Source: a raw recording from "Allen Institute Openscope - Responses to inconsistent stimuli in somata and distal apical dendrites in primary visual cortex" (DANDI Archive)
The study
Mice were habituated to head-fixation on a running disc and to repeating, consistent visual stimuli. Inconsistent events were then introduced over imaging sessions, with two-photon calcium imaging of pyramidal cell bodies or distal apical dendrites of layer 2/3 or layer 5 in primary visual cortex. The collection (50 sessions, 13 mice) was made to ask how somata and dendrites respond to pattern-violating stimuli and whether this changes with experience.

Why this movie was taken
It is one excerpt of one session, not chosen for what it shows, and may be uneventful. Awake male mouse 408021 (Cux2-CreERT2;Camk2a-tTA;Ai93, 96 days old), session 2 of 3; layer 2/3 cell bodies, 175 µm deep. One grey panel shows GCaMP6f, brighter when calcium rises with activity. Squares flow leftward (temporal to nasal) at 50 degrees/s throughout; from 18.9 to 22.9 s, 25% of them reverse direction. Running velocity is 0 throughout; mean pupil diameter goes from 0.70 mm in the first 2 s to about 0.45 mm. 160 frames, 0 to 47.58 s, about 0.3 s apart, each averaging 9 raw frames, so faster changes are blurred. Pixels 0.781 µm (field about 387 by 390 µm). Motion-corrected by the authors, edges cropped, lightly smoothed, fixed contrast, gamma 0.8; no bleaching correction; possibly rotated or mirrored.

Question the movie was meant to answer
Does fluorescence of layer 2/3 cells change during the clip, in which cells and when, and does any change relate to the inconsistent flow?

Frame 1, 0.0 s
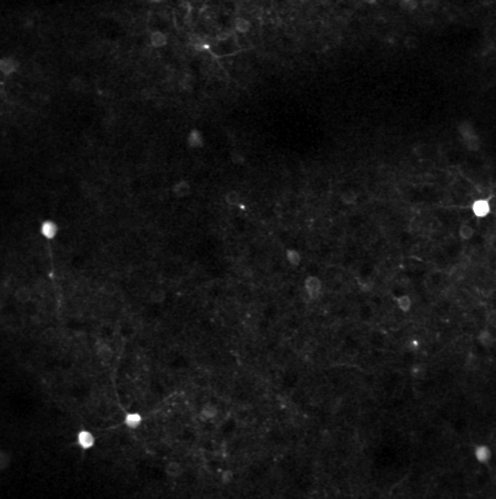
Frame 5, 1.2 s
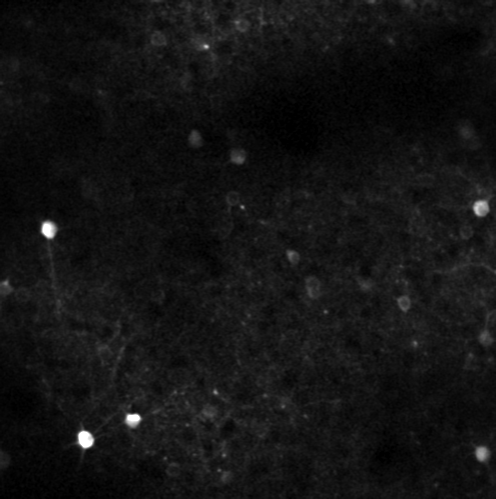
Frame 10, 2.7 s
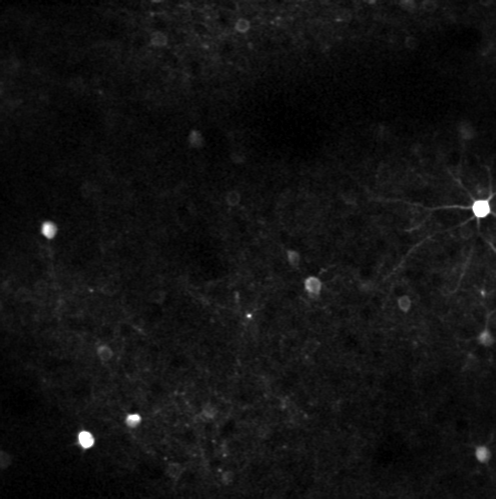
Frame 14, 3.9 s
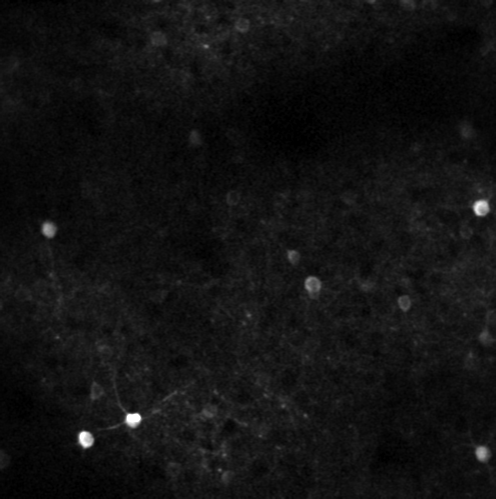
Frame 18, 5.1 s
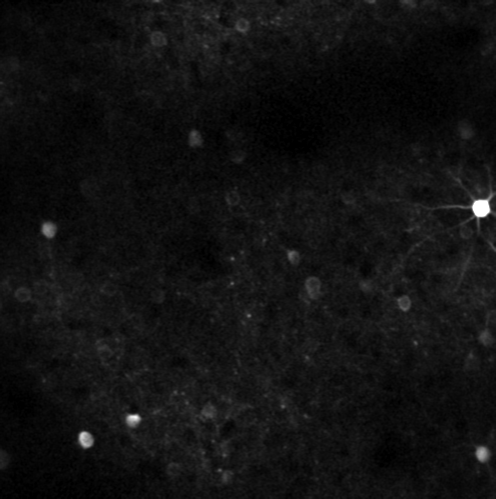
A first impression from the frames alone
A fixed point on the isolated neuron's dendrite brightens repeatedly, sometimes with no somatic burst. Seen: the same compact point stands out at 0.0, 12.9, 16.8, 25.7-26.9, 35.3 and 37.4 s. At 12.9 and 35.3 s the soma stays at its moderate level and the dendrite on either side is faint, whereas the 16.2 s burst lights the whole trunk. Known: spines and short dendritic segments can show synaptic or local regenerative calcium without somatic spikes. Inference: this may be a spine or dendritic hot spot receiving input. A bouton or thin dendrite of another cell crossing at that point would look the same. The notes treat this dendrite mainly as a reporter of backpropagation.

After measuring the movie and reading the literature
Flickering dot probably belongs to another neuron's process
A dot that flickers beside one neuron's dendrite is real, but it stayed dark in that neuron's strongest burst and flickers together with a second spot 29 µm away on two different days, so it is more likely a passing process of another cell than a synapse on this dendrite.

Tests first. The deciding test, a z-stack, cannot be run, and raw 30 Hz frames were not available. The burst test is mixed and one distant-partner test failed; both are given below. All of this concerns one point beside one neuron in one mouse.

The flicker is real. The point flashes 19 times in 47.6 s, and in 16 of 19 events the neighbouring trunk is at baseline. Movement is too small to explain it. One event falls in the inconsistent-flow period, too few to relate to the stimulus.

It is probably not part of this dendrite. Its centre lies 2.0 µm beside the trunk axis. In the strongest burst, at 16.2 s, it rises less than empty positions at the same distance along the trunk (48 against 88-133 units). Trunk activity predicts a basal branch of the same cell (r 0.92) but not the point (0.07). A second point 29 µm away flickers with it: r 0.72 here and 0.87 in a later session at the same offset, against a null limit of 0.44. Event by event it joins 7 of 19 flashes (chance 2.4) and, in the later session, 11 of 24 (chance 5.2), more than any time-shifted comparison; among strong flashes 6 of 12 and 11 of 13. It ignores the isolated neuron's burst.

Against this: of 8 trunk bursts in the two sessions, the point stays within optical blur in 4, is marginal in 1 and is clearly raised in 3, though in two of those it was already bright one frame earlier. The 29 µm partner is missed in most weak flashes. A spot 304 µm away recurs at the same offset by correlation, but its event coincidence is at chance (2 of 19, 1 of 24), so I do not use it. In session 1 the partners do not co-vary at the registered site, where a different arbor interferes.

The simplest reading, about 88%, is a process of another labelled cell passing the trunk; whether it is axon or dendrite, and whether point and partner are one process, is untested inference. A spine driven by a labelled axon remains possible, about 9%.

Could processing have made it? Nine-frame averaging (0.3 s) may merge or blur events and hide fast burst-to-point delays; smoothing (0.8 px) widens the point. Neither makes a fixed point flicker. The depth of the optical section could place a neurite above or below the trunk apparently beside it, which favours this reading. The clip is 48 s of a 70-minute session, so rates are only local.

The source paper segments somata only in this plane. Separating spine, shaft and bouton signals is established practice (PMC6664352, PMC11021036). Nothing general is new here.

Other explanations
A. Spine on this trunk, perhaps driven by a labelled axon whose sister bouton is the 29 µm partner (about 9%). For: 2 µm is a spine-like distance; local events without shaft signal; such an axon explains the partner; 3 of 8 trunk bursts coincide with a raised point. Against: no rise above blur in the strongest burst or in 4 of 8 overall, whereas a spine is normally invaded by backpropagating calcium (established knowledge); peak amplitude (about 500 units) exceeds the trunk's burst amplitude (335).
B. Regenerative hot spot in the trunk itself (about 1%). Against: centre 2 µm off axis, flanking trunk at baseline in 16 of 19 events, a co-active partner off this cell.
C. Motion, focus, scan or saturation artefact (about 1%). Against: jitter 0.23-0.26 px, same registered place on another day.
D. Chance co-fluctuation with the 29 µm partner (under 1%). Against: exceeds every circular shift in both sessions at event level.
E. Two separate cells firing together rather than one process: not excluded; the point would still probably not be this dendrite's.

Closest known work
Nearest opened: PMC6664352 (keyword passages), review of in vivo calcium signals in somata, axons and dendrites. Same: spine, bouton and backpropagation signals must be separated, usually by regressing out the shaft; boutons report their own cell. Different: dedicated recordings of identified bouton-spine pairs, not a chance point in a soma-plane movie. Left as new: nothing general, only this one instance.
PMC11021036 (keyword passages): AUTOTUNE, shaft subtraction for spines in mouse V1; same test logic, but for visible spines.
PMC10192216 (opened): source; pairwise correlation used to recognise pieces of one process.
PMC6974354 (search abstract only): L5 soma-tuft coupling in V1; other cells and compartment.
PMC12488484 (search abstract only): boutons of the same corticostriatal axon; other region.

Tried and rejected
My first version leaned on a 304 µm partner; event-level testing put it at chance, so the claim is narrowed to the 29 µm partner. It also treated the burst test as clean; counting all bursts gave 4 of 8 silent, 1 marginal, 3 raised, so the probability was lowered from 94% to 88%. Robust regression of the point on trunk and background gave an unphysical background coefficient (4.6) because nearby background carries spill-over; direct trunk z and position controls were used instead. Several s3-only partners are weak in session 2 (r 0.24-0.37), and a fourth session-2 partner (259,-53) does not hold up (second-half r 0.19; 0.29 in session 3). The session 1 dot was first taken as the same point; registration puts it about 4 px away and its seed map is another arbor (r up to 0.97). At the registered site in session 1 the partners are uncorrelated (r 0.00-0.13), which is a failure to replicate, although contamination by that dot (r 0.62) makes it weak. Another dot on the same row that is lit in some frames was not pursued. Movies of other mice cannot contain this point and were not opened.

